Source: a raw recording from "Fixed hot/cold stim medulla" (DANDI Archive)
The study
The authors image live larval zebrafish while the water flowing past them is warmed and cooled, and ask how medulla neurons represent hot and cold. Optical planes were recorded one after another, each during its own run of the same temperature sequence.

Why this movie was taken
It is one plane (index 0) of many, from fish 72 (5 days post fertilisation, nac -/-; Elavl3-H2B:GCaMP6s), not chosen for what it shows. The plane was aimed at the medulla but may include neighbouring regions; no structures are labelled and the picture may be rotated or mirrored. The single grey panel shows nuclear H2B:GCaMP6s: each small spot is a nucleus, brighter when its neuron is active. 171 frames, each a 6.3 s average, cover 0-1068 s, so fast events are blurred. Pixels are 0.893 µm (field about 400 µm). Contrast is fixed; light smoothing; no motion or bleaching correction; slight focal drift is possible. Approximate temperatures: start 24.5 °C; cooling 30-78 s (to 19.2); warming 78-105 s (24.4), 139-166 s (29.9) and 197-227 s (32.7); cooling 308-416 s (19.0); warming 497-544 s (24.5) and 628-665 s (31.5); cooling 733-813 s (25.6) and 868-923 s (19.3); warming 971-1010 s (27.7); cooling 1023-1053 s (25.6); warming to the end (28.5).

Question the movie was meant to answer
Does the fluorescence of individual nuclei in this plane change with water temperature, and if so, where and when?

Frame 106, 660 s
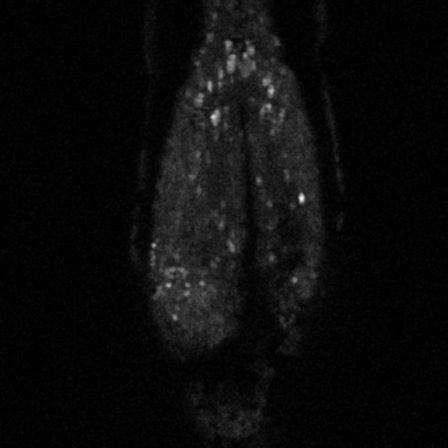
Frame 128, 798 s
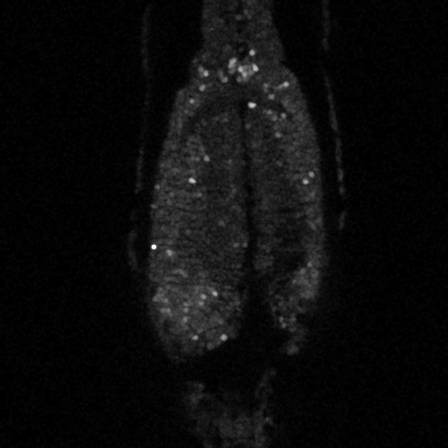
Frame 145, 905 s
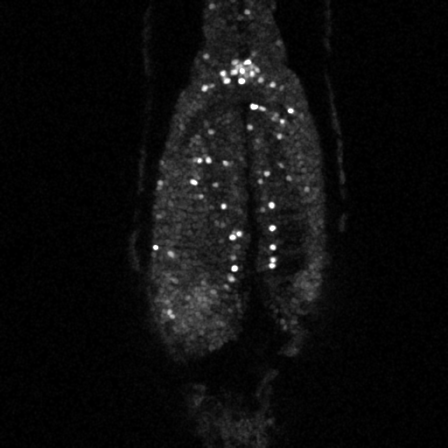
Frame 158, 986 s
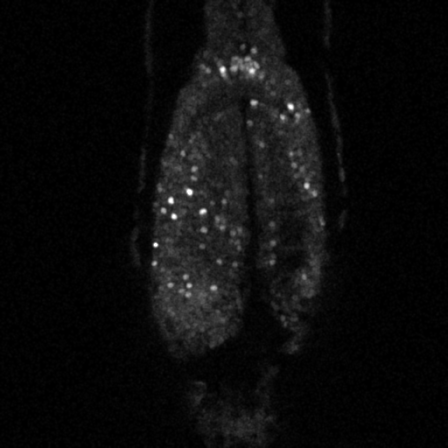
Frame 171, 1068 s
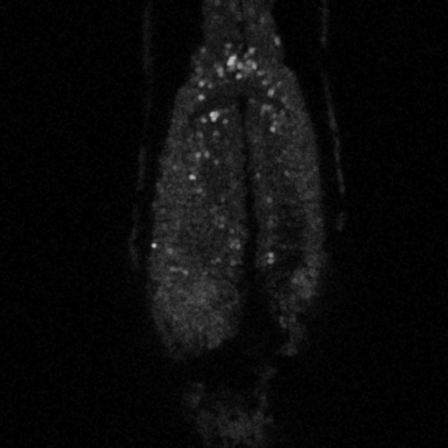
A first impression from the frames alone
One-sided ensemble burst during steady cold with no thermal trigger. At 942 s dozens of tightly packed nuclei in one half light up together while the mirror region stays at its ordinary level. Most are dark at 911 s and the group is nearly gone by 961 s. The water is held near 19.3 °C, and neighbouring nuclei, the midline rows and the band chain stay sharp and in place, so a focus shift is unlikely. The group is far denser than any thermally recruited set and does not appear in the other sampled frames, including the longer cold hold. It could be a turn-related or oscillator-like lateralised hindbrain ensemble, a vestibular or proprioceptive response to an asymmetric struggle, or local hyperexcitability in the cold. Inference: strong lateralisation without visible blur favours a directional motor or internal-state event over a whole-body struggle.

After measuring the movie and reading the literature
One-sided burst of packed hindbrain neurons in cold
While the water was held steadily cold, about 30 tightly packed neurons on one side of a young zebrafish's hindbrain lit up together once for about 20 seconds, with no equal burst in the matching area of the other side in that image plane; the cause is unknown.

What this cannot show comes first: the cause. There is no record of behaviour, nerves or contact, and each frame averages 15 raw frames. Averaging could merge firings spread over 6.3 s into one apparent volley, so 'together' means within one frame. It could not create a patch on one side. The picture is a single plane, not a projection, but a tilted plane could hide a partner group on the other side.

What is seen is one event. At 936-961 s, with water near 18.7 °C, a patch of about 77 x 54 µm in one half of the hindbrain brightened as sharply separate nuclei. Of 24 nuclei visible there at rest, 19 rose; of 30 strong responders, 23 had been silent just before. Their mean signal went from 12 to 96 grey levels in one frame and fell with a time constant near 9.4 s, approximate because some peaks saturate. The patch gained 33 onsets, its mirror 6. In-plane registration, the rest of the image and background were steady. The first reader's observation is therefore confirmed, except that the patch lies on the concave side of the arched band.

Several results limit its meaning. In the earlier, longer cold hold at most 27% of the group was active: 1 of 2 holds has the burst, so cold alone is not sufficient but may be permissive. In the field-wide event at 101 s, 16 of the 30 nuclei rose and 8 passed half their burst size; the overall map still matched poorly, r 0.21-0.23 even after blurring. The group is thus not wholly separate from struggle-like activity. Smaller one-sided onsets also occur in this movie, 16 against 1 and 15 against 0. None of 5 other movies has a clear twin, but none samples this plane.

The reader's directional motor or internal-state meaning is only partly supported. Sidedness is shown in this plane; a motor role is untested. Onsets outside the patch rose from 15 to 26 at the burst, though earlier frames reached 36-51. I lean to one-sided sensory or visceral input (35%), with local hyperexcitability and a turn-related ensemble at 25% each.

The record does not mention the event and no source paper was found. The nearest paper opened, PMC6424556, describes localised ensembles in drug-treated larvae and rare ones in controls. What remains new is one example in an untreated fish's hindbrain during cold, with no established cause.

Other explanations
1. Local hyperexcitability or microseizure-like discharge, perhaps cold-favoured: about 25%. FOR: most resting nuclei join (19 of 24), bright core, 18.7 °C. AGAINST: 1 event; 0 in the longer hold at 18.6 °C; no order from centre to rim resolved (rho -0.16, n 17).
2. Turn-related or other directional motor/internal-state ensemble: about 25%. FOR: one-sided; lateralised hindbrain activity in turning is known; onsets outside the patch rose from 15 at f150 to 26 at f151, and 12 opposite-medial onsets appeared. AGAINST: 12 is ordinary (18 of 167 frames reach it), outside onsets were higher at f145-149 (36-51), and no movement was seen. Not excluded.
3. Struggle: about 5%. f17 recruits both sides (28 vs 32) and its map matches poorly (r 0.21-0.23 even after blurring), but 16 of 30 burst nuclei respond then, so the group is not exclusive to the burst.
4. Focus, scan or laser artefact: under 3%; axial shift cannot be measured directly, but unchanged neighbours make it unlikely.
5. Direct temperature response: under 5%; temperature was flat. Cold as a permissive state is not excluded, since the one event fell in a cold hold.
6. Glial, injury or dying-cell event: about 5%. Return to baseline argues against.
7. Hidden opposite partner through tilt: about 25% as a limit on sidedness, not an alternative cause.

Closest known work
NEAREST: PMC6424556 (opened, passages): spatially localised ensembles between seizures in PTZ-treated larvae; ensembles rare in controls; cites confined 'microseizures'. Same: compact synchronous group. Differs: tectum, drug, other indicator. What is left as new is only the setting: one untreated fish, hindbrain, one side, during cold.
PMC8996001 (opened, passages): cooling to 11 °C gives a calcium surge in pretectum and hindbrain. Same: cold, nuclear GCaMP6s. Differs: much colder, seen in median frame fluorescence.
PMC3674334 (opened, passages): left/right segregated hindbrain activity, including inferior olive, in optomotor turning. Differs: repeated and tied to direction.
PMC7607007 (opened, passages): fin skin sensory neurons in lateral rhombomere 7/8, 2-7 cells labelled per fish. Anatomy only; makes touch input plausible.
PMC12262466 (opened, abstract text only): flow-driven lateral-line neurons, some with unilateral projections.
PMC6134141 (opened, passages): hindbrain in swimming; struggles excluded.
PMC5608914 (not opened, abstract): self-oscillating hindbrain population; this group fired strongly once, unlike an oscillator.

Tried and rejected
In-plane motion, background or illumination change: rejected. General struggle as the whole account: rejected, with partial sharing at f17. Repeat in cold hold 1: not found. Centre-to-edge wave: no order found, but only a slow wave is excluded. Opposite-medial co-activation: ordinary count, not claimed. Suppression elsewhere at f151: a bright cell was already falling and 37 offsets is below the cold-hold median of 44; not claimed. Clear twin in other movies: none, though smaller or less one-sided onsets exist. My first wording that nearly all nuclei join and that movement elsewhere was lower than before is narrowed here.

